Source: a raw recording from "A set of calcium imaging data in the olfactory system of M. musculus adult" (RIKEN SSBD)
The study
Two-photon GCaMP imaging of the olfactory system in living adult mice, comparing activity during nasal airflow and during odors at several dilutions.

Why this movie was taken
It is one trial of a concentration series that also includes a blank and other dilutions. The mouse is tracheotomized, with artificial sniffing (one cycle per 0.6 s, inferred). The signal is GCaMP3 (brighter when calcium rises) in mitral/tufted cells of the olfactory bulb, probably dendrites in glomeruli (inferred). The odor is 'Hex' (hexanoic acid or hexanal) at 1:2700, read from the file label. Stimulus times are not recorded; onset at about 55 s is only inferred from other sampled trials of the series, and the offset is unknown. Both panels show the same 509 x 24 µm strip. Top: fluorescence in gray, lightly smoothed. Bottom: dF/F against the mean of 48-53 s, blurred by 4 µm: black no change, red +30%, yellow +80%, white +150% or more, blue -25%, cyan -50%. Frames are 0.106 s apart, each the mean of 3 scans, from 48.0 to 69.8 s of a 73 s recording. Motion and bleaching are not corrected and detector offset is not subtracted. The trial was not chosen for its content and may be uneventful.

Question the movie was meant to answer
Does fluorescence along the strip change during the trial, and if so when, where and in which direction?

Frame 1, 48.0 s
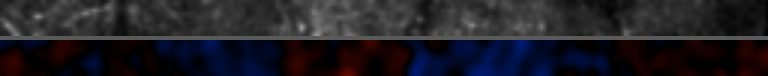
Mitral and tufted cells are the output neurons of the olfactory bulb. Each sends an apical dendrite into usually one glomerulus, where it receives glutamate from sensory axons that all express the same odorant receptor, while periglomerular and other local interneurons shape and can suppress that drive. GCaMP3 here reports calcium entering these cells with synaptic input and firing. Because the mouse breathes through a tracheotomy, artificial sniffing sets nasal airflow, about one cycle per 0.6 s. From other work, airflow itself can drive sensory neurons mechanically, so the bulb may be rhythmically active before odor arrives. The experiment asks how a dilute odor changes that activity, by excitation, suppression or both, glomerulus by glomerulus.

At 48.0 s, probably well before odor, the dendrites are near baseline but not uniform. A brighter, fine-textured patch of neuropil mid-strip, ending at a dark gap, sits slightly above its own mean, while the neuropil on both sides is slightly below. Because part of this pattern follows the tissue's borders, these patches are probably separate glomeruli at different activity levels or sniff phases, though noise or slight motion could contribute. One frame cannot show a rhythm, and this moment belongs to the reference period, so these small differences are not odor responses.

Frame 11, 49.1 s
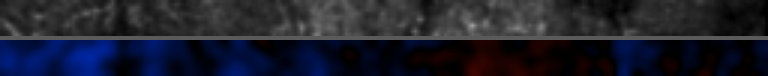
The mitral/tufted dendrites keep their average resting calcium level, but a regular swing of a few percent rides on it. Neuropil beyond the mid-strip gap is high at 48.3-48.4 s and again at 48.8-49.0 s, and low at 48.1 and 48.6-48.7 s. The thin processes and the brighter patch before the gap do nearly the opposite. Two such cycles, each about 0.6 s, fit the inferred sniff, so airflow-driven input reaching neighbouring glomeruli at different phases is a good candidate. In other work, mitral and tufted cells lock to sniffing without odor, which is thought to come partly from mechanosensation (PMC7378796).

The end with thin, fibre-like processes swings most, from about 6% above its mean at 48.6-48.7 s to 10% below at 49.1 s. Because the processes and the neuropil across the neighbouring dark gap dim together, tissue moving with the airflow is a rival explanation. This is pre-odor variability against which a later response must stand out.

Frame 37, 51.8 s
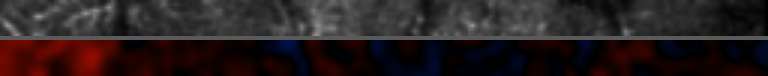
The mitral/tufted dendrites still show no lasting change in calcium, but their swing is clearly sniff-paced. The thin processes are high at 49.9, 50.4, 51.1 and 51.7 s, reaching about 12% above their mean, and low at 49.6, 50.2, 50.9 and 51.4 s. Neuropil beyond the mid-strip gap is high at 49.6, 50.1-50.2, 50.8 and 51.4 s, up to about 8%, so it trails the thin processes by roughly 0.3 s, half a cycle. The patch before the gap moves nearly with the thin processes.

Airflow could drive separate glomeruli at different phases, as the sharp change of phase at the gap suggests. Movement could also contribute: the thin processes show slightly more contrast whenever they brighten. But they do not shift sideways measurably, and their bright and dim parts swing by similar fractions, so a focus shift need not account for the whole swing. With odor probably still to come, neither region shows a response.

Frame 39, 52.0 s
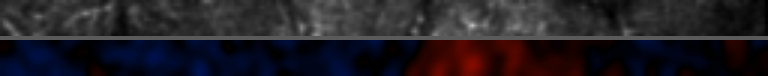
The two regions trade places again within about 0.2 s: the thin processes drop from about 10% above their mean to slightly below it, while neuropil beyond the mid-strip gap climbs from near its mean to about 8% above, and to about 15% at its brightest point. This is one more turn of the 0.6 s cycle, with the two regions half a cycle apart.

The rise begins sharply at the gap, as expected if one glomerulus receives an airflow-driven burst of input. The thin processes' fall is small and takes two to three tenths of a second. Purified GCaMP3 releases calcium with a half-time of about 0.13 s at 37 °C (PMC4630588), so falling calcium could produce it, as could slight movement out of focus. This is within the reference period and before the inferred odor onset, so it is not evidence of an odor response.

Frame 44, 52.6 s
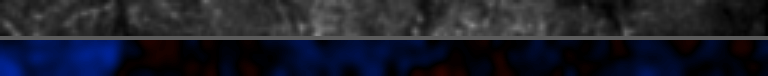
The sniff-paced swing continues. The thin processes brighten to about 6% above their mean at 52.2 s and fall to about 9% below by 52.6 s, with the patch before the mid-strip gap peaking at the same time and the neuropil between them peaking about 0.1 s later. Neuropil beyond the gap loses most of its small excess within 0.1 s and is slightly below its mean by 52.5 s, again opposite to the rest.

The processes' low is somewhat deeper than the usual trough, so a slow downward drift lies under their cycle; a small change in focus or in airflow drive could cause it. Its sharp stop at a dark gap may mean that neighbouring structures move or respond differently. The falls are only a few percent, so their speed does not by itself separate calcium from movement. Nothing persists, and odor is probably still to come, so this dip should not be read as odor-evoked suppression.

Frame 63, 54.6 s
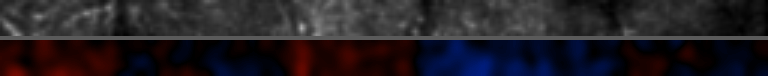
The mitral/tufted dendrites still hold a fluctuating baseline at the sniff pace. Neuropil between the thin processes and the brighter patch rises to about 4-7% above its mean at 53.0, 53.5 and 54.1 s. The thin processes peak close to the same moments, at 53.0, 53.5 and 54.0-54.1 s. Their cycle rides on a slow drift from below the mean up to about 5% above it by 54.1-54.6 s. Curved processes in the neuropil show slightly more contrast at the highs, so focus movement may contribute.

Beyond the mid-strip gap the neuropil opposes them: down at 52.9 s, up at 53.1-53.2 s, down at 53.5 s, up at 53.7 s, down at 54.0 and again at 54.6 s. The changeover at the gap fits separate glomeruli driven at different sniff phases, although neighbouring tissue tilting in opposite directions is not excluded. The same opposed rhythm runs in the blank trial, so it needs no odor. Nothing persists that would mark an odor response.

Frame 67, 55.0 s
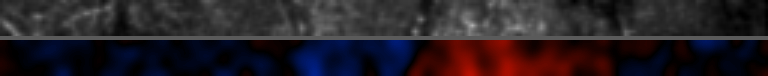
The strip repeats its sniff cycle, but with a first hint of something more. The thin processes brighten to about 12% above their mean at 54.7-54.8 s and slip just below it by 55.0 s, as in earlier cycles. Neuropil beyond the mid-strip gap goes from about 6% below its mean to about 12% above between 54.8 and 55.0 s, at the time when its own rhythm would lift it. The patch before the gap declines first, already below its mean by 54.9 s, in keeping with its usual phase.

The rise beyond the gap is somewhat larger than its highest earlier swing, about 8%, and the dim far flank, which had barely moved before, is up by about 5%. Odor-driven sensory input may therefore be adding to an airflow-driven swing, close to the inferred odor onset. A single frame slightly above the range cannot settle this; only a rise outlasting a sniff would suggest an odor response.

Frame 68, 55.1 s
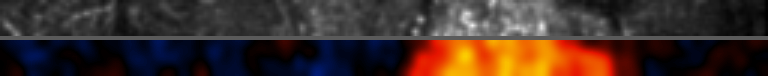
The mitral/tufted dendrites beyond the mid-strip gap are probably starting an excitatory response. Their signal climbs from about 12% above its mean to roughly 50-60% above within 0.1 s, far more than any earlier swing, and near the inferred odor onset. Sensory axons carrying a receptor sensitive to this odor could be releasing glutamate there, depolarising the dendrites and letting calcium in.

The rise fills the neuropil between two dark gaps, roughly 120-135 µm, and is weaker, about 33%, in its dim far flank. That would fit one large glomerulus or two neighbours. The patch before the gap recovers slightly towards its mean, and the thin processes barely change. Tilting tissue should have kept the two sides opposed, so movement is a weak explanation here. Whether the rise outlasts a sniff is still untested.

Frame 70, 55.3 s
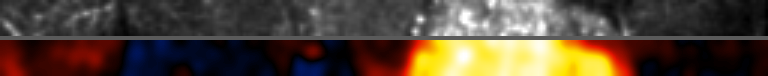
The mitral/tufted dendrites beyond the mid-strip gap keep gaining calcium, making an excitatory odor response much more convincing. Their signal roughly doubles its baseline by 55.2 s and then rises more slowly, to about 100-150% above it at 55.3 s. This slowing could mean that the first burst of sensory input is tapering or that GCaMP3 is catching up with calcium that entered earlier. The same bright structures intensify in place, so movement cannot readily explain a rise this large.

The dim far flank, weaker at 55.1 s, now reaches roughly 80-100%. Its nearly shared timing fits one glomerulus with uneven baseline brightness, though two co-activated glomeruli remain possible.

Neuropil just before the gap rises slightly, perhaps partly from scattered or out-of-focus light. The thin processes also rise modestly, within their pre-odor range, while the neuropil next to them stays slightly low, too weakly to indicate suppression. Excitation is therefore local, but has not yet outlasted one sniff.

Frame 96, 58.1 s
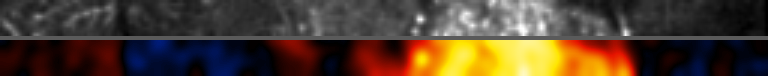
The mitral/tufted dendrites beyond the mid-strip gap sustain their calcium rise for about 3 s, five sniffs, which supports an odor response rather than a single airflow burst. The core peaks with every sniff, at 55.3, 55.8, 56.5, 57.1 and 57.6 s, with troughs between, so sensory axons are probably releasing glutamate once per sniff while GCaMP3 sums calcium across them. These peaks coincide with those of the thin processes; before odor the core was half a cycle behind them, so odor drive has replaced or overridden its former rhythm. Its highest sniff averages about 130% above the mean, with parts near 150%, and later peaks are lower, near 113% by 57.6 s. The far flank declines in proportion, favouring one unevenly driven glomerulus.

The patch next to the gap gains about 13%, perhaps scattered light. The thin processes keep their cycle but average about 10% higher; a similar rise in the blank argues against an odor effect. Their neighbouring neuropil is about 2% low, as in the blank, but its sniff swing shrinks to a third, which the blank does not show, so lateral inhibition is possible.

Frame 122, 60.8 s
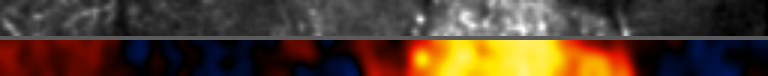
The mitral/tufted dendrites beyond the mid-strip gap keep their raised calcium for almost 6 s, still driven afresh at each sniff. The core rises and falls every 0.6 s, peaking near 105% above its mean at 58.3 s, 102% at 59.4 s and 95% at 60.7 s, while its troughs sink from about 70% to 57%. Both peaks and troughs slide down, so the response is adapting slowly rather than waxing and waning at random. In other work, habituation of bulb responses during prolonged odor was traced mainly to the sensory neurons (PMC4585128); thinning odor or growing inhibition could act here too. The far flank follows the same course, favouring one unevenly driven glomerulus, although two sharing input remain possible.

The thin processes continue their own 0.6 s cycle in step with the core, high at 58.3, 58.9, 59.4, 60.2 and 60.7 s. Neuropil beside them stays about 2% low with an unusually flat sniff swing, so some inhibition of neighbouring glomeruli by the active one remains possible.

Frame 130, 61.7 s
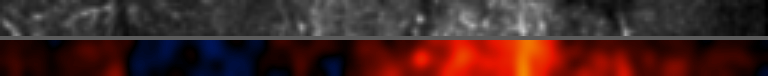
The mitral/tufted dendrites beyond the mid-strip gap appear to be losing their odor drive. Their core completes one more sniff cycle, from about 55% above its mean at 61.0 s to 85% at 61.2 s, and then falls through 61% at 61.5 s and 43% at 61.6 s to about 27% at 61.7 s, lower than any trough since the response built up. Sensory axons are probably releasing less glutamate, most simply because odor is clearing, so calcium is pumped out. Losing half the excess in about 0.25 s is possible for GCaMP3, whose calcium release has a half-time near 0.13 s at body temperature (PMC4630588), so movement is not needed to explain it.

A narrow process crossing the core stays brighter, near 50%, while rounded structures around it fade. The far flank falls a little faster, to about 13%. The thin processes peak at about 23% at 61.2-61.4 s and fall on their usual cycle. Dim tissue past the far flank rises to about 8%. Only failure to rebound at the coming sniff would show the response ending.

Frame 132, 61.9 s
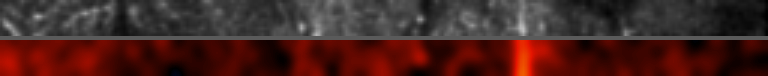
The mitral/tufted dendrites beyond the mid-strip gap have lost most of their odor-evoked signal, and a sniff has passed without reviving it. Their core falls to about 17% above its mean at 61.8 s and 9% at 61.9 s, about level with the neuropil before the gap. By its rhythm during odor it should have peaked near 61.8 s, together with the thin processes; these do rise, to about 14%, but the core does not. Sensory axons have probably stopped delivering odor-driven glutamate, so calcium is pumped out faster than it enters, along the same smooth decay as before.

Neuropil beside the thin processes climbs to about 6% above its mean, its first swing of pre-odor size since the response began. That would fit release from inhibition imposed by the active glomerulus, though a change in airflow could do the same.

One narrow process crossing the core keeps about 40% excess. It could be a dendrite clearing calcium more slowly or still being driven, or a structure moving into focus.

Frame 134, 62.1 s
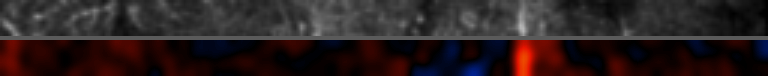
The mitral/tufted dendrites beyond the mid-strip gap have returned to their pre-odor level, so odor-driven input to them has probably ended or become very weak. Their core falls from about 9% above its mean to near it at 62.0 s, and by 62.1 s averages slightly below, with parts up to about 13% below. The missed sniff peak at 61.8 s makes response termination more likely than a trough between sniffs. The slight undershoot could reflect local inhibition outlasting the odor, but is still within the pre-odor range.

The narrow process declines only slowly, from about 40% to 35% excess, while its surroundings have emptied. That fits calcium being cleared more slowly there, or weak continued entry. A modest excess of about 11% also remains just beyond it.

The thin processes drop from about 14% to 5% above their mean, the falling part of their sniff cycle. Tissue past the far flank, about 8-10% up at 61.8-61.9 s, also falls back near its mean.

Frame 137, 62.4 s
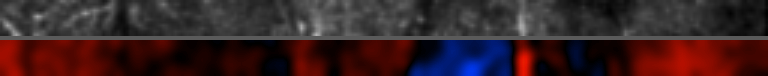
The mitral/tufted dendrites that responded most strongly now fall below their pre-odor level. Between the gap and the narrow process, their signal sinks from near its mean to about 10% below on average by 62.4 s, and to more than 20% below in the deepest part, beyond the range of their pre-odor swings. Inhibition from periglomerular or other local interneurons could outlast the odor, or the sensory axons could be releasing less than their airflow-driven background, though a focus change could also dim this tissue. The deficit stops at the narrow process while the far flank stays near its mean, making two glomeruli somewhat more plausible.

The narrow process eases from about 35% to 21% excess, as slow calcium clearance predicts.

Tissue past the far flank jumps to about 15% above its mean by 62.3 s, well above anything it did before odor. With its first rise at 61.8 s and the low between, this looks like bursts at successive sniffs. Delayed or offset excitation of another glomerulus would do this; movement remains possible. The thin processes' rise to about 11% at 62.4 s is their usual cycle.

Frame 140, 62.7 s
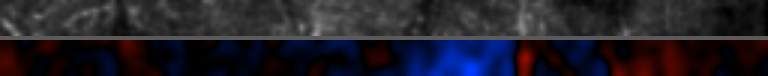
The mitral/tufted dendrites between the gap and the narrow process keep sinking slowly, from about 10% to 13% below their pre-odor level on average and to about 25% below in the deepest part. The thin processes meanwhile rise to about 16% at 62.5 s and return to their mean by 62.7 s, an ordinary sniff swing. The core shows no matching or opposing swing, although it had one before odor. A cyclic focus change therefore does not explain the deficit, and airflow may no longer be driving these dendrites effectively. Adapted sensory axons or local interneuron inhibition could do this, since the reference level already includes ongoing activity. A lasting focus shift remains possible, and less than a sniff has been tested.

The narrow process fades from about 21% to 10% excess, further supporting slow calcium clearance. Tissue past the far flank falls to about 5%, which by its recent timing is the trough between two sniff-paced highs rather than the end of its excess.

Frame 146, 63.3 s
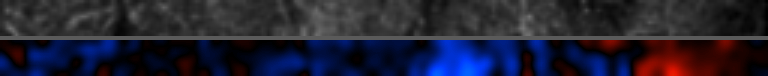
The mitral/tufted dendrites that responded most strongly settle at about 15-17% below their pre-odor level, deepest parts 25-30%. Their deficit now spans more than one sniff without any sniff swing, so weaker airflow-driven input, or inhibition by local interneurons, gains support; a lasting focus shift is not excluded. The narrow process fades from about 10% excess to near its mean, completing a decay several times slower than that of the surrounding core, as slow calcium clearance or lingering entry predicts.

The thin processes rise to about 10% at 63.1 s, then return to their mean or just below. With highs near 61.2, 61.9 and 62.5 s, this continues their 0.6 s cycle, so airflow or breathing still reaches the tissue.

Tissue past the far flank climbs to about 18% above its mean at 62.9 s, the highest yet, and keeps about 11% at 63.3 s. Its sniff swing is about twice its pre-odor size and rides on a raised level. Delayed or offset excitation of a neighbouring glomerulus, released from inhibition or newly driven, is now a serious possibility, though slow tissue drift could add to it.

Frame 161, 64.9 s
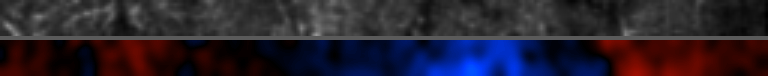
The mitral/tufted dendrites that responded most strongly remain suppressed, about 16-18% below their pre-odor level on average. The deficit has now lasted about 2.5 s, four sniffs, and keeps the same sharp edge at the gap, so a passing dip or uniform bleaching is unlikely. Weaker airflow-driven input, local interneuron inhibition or a slow potassium current left by strong firing could explain it. The far flank is now also slightly low, weakening my earlier use of its near-mean level as a sign of two glomeruli.

The thin processes keep swinging, higher near 63.7, 64.3 and 64.9 s, on the 0.6 s cycle. The core no longer swings at all, although it did so by about 4% before odor. A small fixed shift of focus would not be expected to abolish the rhythm, so loss of airflow-locked calcium is the better explanation.

Tissue past the far flank stays about 9-18% above its mean, brightening once per sniff, most at 63.6, 64.2 and 64.7 s. Delayed or offset excitation of a neighbouring glomerulus is more plausible now that it lasts. A spot at its border also stays brighter than before odor, so a local shift in focus could still contribute.

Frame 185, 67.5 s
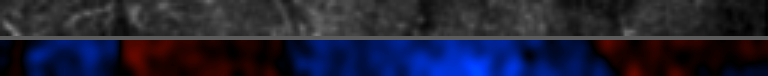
The mitral/tufted dendrites that responded most strongly remain suppressed without visible recovery, staying about 16-18% below their pre-odor level. The deficit has now lasted about 5 s, roughly eight sniffs. Sensory neurons still adapted after the odor could be passing on less airflow-driven input, and local interneuron inhibition or a slow potassium current could add to this. Uniform bleaching does not fit, because the patch just before the gap still returns near its mean at its sniff highs, although it too has drifted slightly down.

The thin processes are high at 65.4-65.5, 66.1, 66.7-66.8 and 67.3 s and low between, so the sniff cycle runs on, and the patch before the gap follows it. The core stays flat. Movement this tissue shares with its neighbours should still show there, so the missing swing points to lost airflow drive, with a lasting local focus shift now a less likely account.

Tissue past the far flank keeps a raised, sniff-paced level that weakens slowly, from highs of about 12% near 65.4 s to 10% near 67.2 s, with lows of about 3-4% by 67.0-67.5 s. Its delayed excitation, if that is what it is, appears to be fading.

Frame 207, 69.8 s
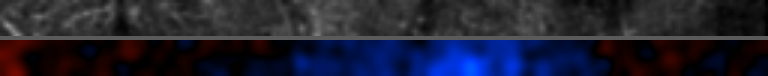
The mitral/tufted dendrites that responded most strongly remain suppressed to the end, about 14-18% below their pre-odor level on average and 25-28% in the deepest parts. The deficit has lasted over 7 s, about twelve sniffs, with no sniff rhythm returning. Weaker airflow-driven input, interneuron inhibition or a slow potassium current could hold calcium down; a lasting focus shift could dim the tissue but would not readily remove its rhythm. The patch before the gap now averages about 5% low, so bleaching or a broader fall in drive may add a small part.

The thin processes cycle on, high at 67.9, 68.5, 69.1 and 69.7 s and low between. Tissue past the far flank still brightens with each sniff but is only a few percent above its mean, so its delayed excitation is nearly over.

In this trial, excitation was local and followed by lasting suppression at the same site. In the blank, this site shows neither: it stays within about 13% of its mean and keeps its sniff rhythm to the end, which supports odor as the cause of both.

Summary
Mitral and tufted cells receive glutamate from olfactory sensory axons in glomeruli, while local interneurons restrain them. GCaMP3 reports the resulting calcium, probably in their dendrites here. From 48 to 54.8 s calcium only swung by several percent at the 0.6 s sniff, with the neuropil beyond the mid-strip gap half a cycle out of step with the thin processes and the patch before the gap. At 55.0-55.1 s the neuropil beyond the gap began a strong rise, reaching on average about 130% above its mean by 55.8 s and 150% in places. It peaked at every sniff, now in step with the thin processes, and declined slowly to about 85% at the last peak, 61.2 s, as adapting sensory input would predict. It then decayed with a half-time of about 0.27 s, compatible with GCaMP3 and calcium clearance, and settled about 17% below baseline until 69.8 s. There its sniff rhythm almost vanished while neighbours kept theirs. Adapted input, inhibition or a potassium current could explain this. The thin processes kept swinging every 0.6 s, from airflow-driven activity, movement or both.

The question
Yes, fluorescence changes, first upward and then downward at the same site. The rise is clear: it starts at 55.0-55.1 s, fills about 135 µm between two dark gaps and lasts until about 61.5 s (compare 54.6 and 60.8 s). The decrease is also clear: it appears at 62.1 s, leaves the pre-odor range by 62.4 s and persists at 69.8 s. Smaller changes occur elsewhere. Tissue past the far flank rises about 10-18% after 62 s. The patch next to the gap gains about 13% during the response, perhaps scattered light. The thin processes average about 10% higher from 55.7 to about 62.5 s, but do so in the blank too. The blank shows neither the strong rise nor the lasting deficit, and trials at 1:8100 and 1:900 repeat both, so odor is the likely cause. Unrecorded stimulus times still prevent exact latencies.

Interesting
First, suppression outlasts excitation at the same site for over 7 s, and the site loses its airflow-locked swing (about 4% before odor, 0.5% after). At 1:100 it instead kept swinging above baseline for several seconds, perhaps because odor lingered. I am confident of the deficit, which recurs at 1:8100 and 1:900, and moderately confident that it reflects lost airflow drive rather than focus. Imaging sensory axon terminals, and blocking GABA receptors, would separate adapted input from inhibition.

Second, one narrow process within the responding neuropil decayed about three times more slowly than its surroundings, from about 40% excess at 61.9 s to baseline by 63.3 s. The same place does so at 1:8100 and 1:900, which argues against chance movement. It could be a dendrite that clears calcium slowly or keeps firing. Sparse labelling would test this.

Third, neighbouring neuropil changed its rhythm rather than its mean. Beside the thin processes the sniff swing fell from about 3% to 1% during the response, and past the far flank from about 1.7% to 0.4%, then rose to about 3.8% with a raised level afterwards. These changes recur in the other odor trials; in the blank the first swing barely changed and the second fell only partly. Lateral inhibition followed by release or offset excitation would fit, with moderate confidence. Activating the responding glomerulus alone would test it.

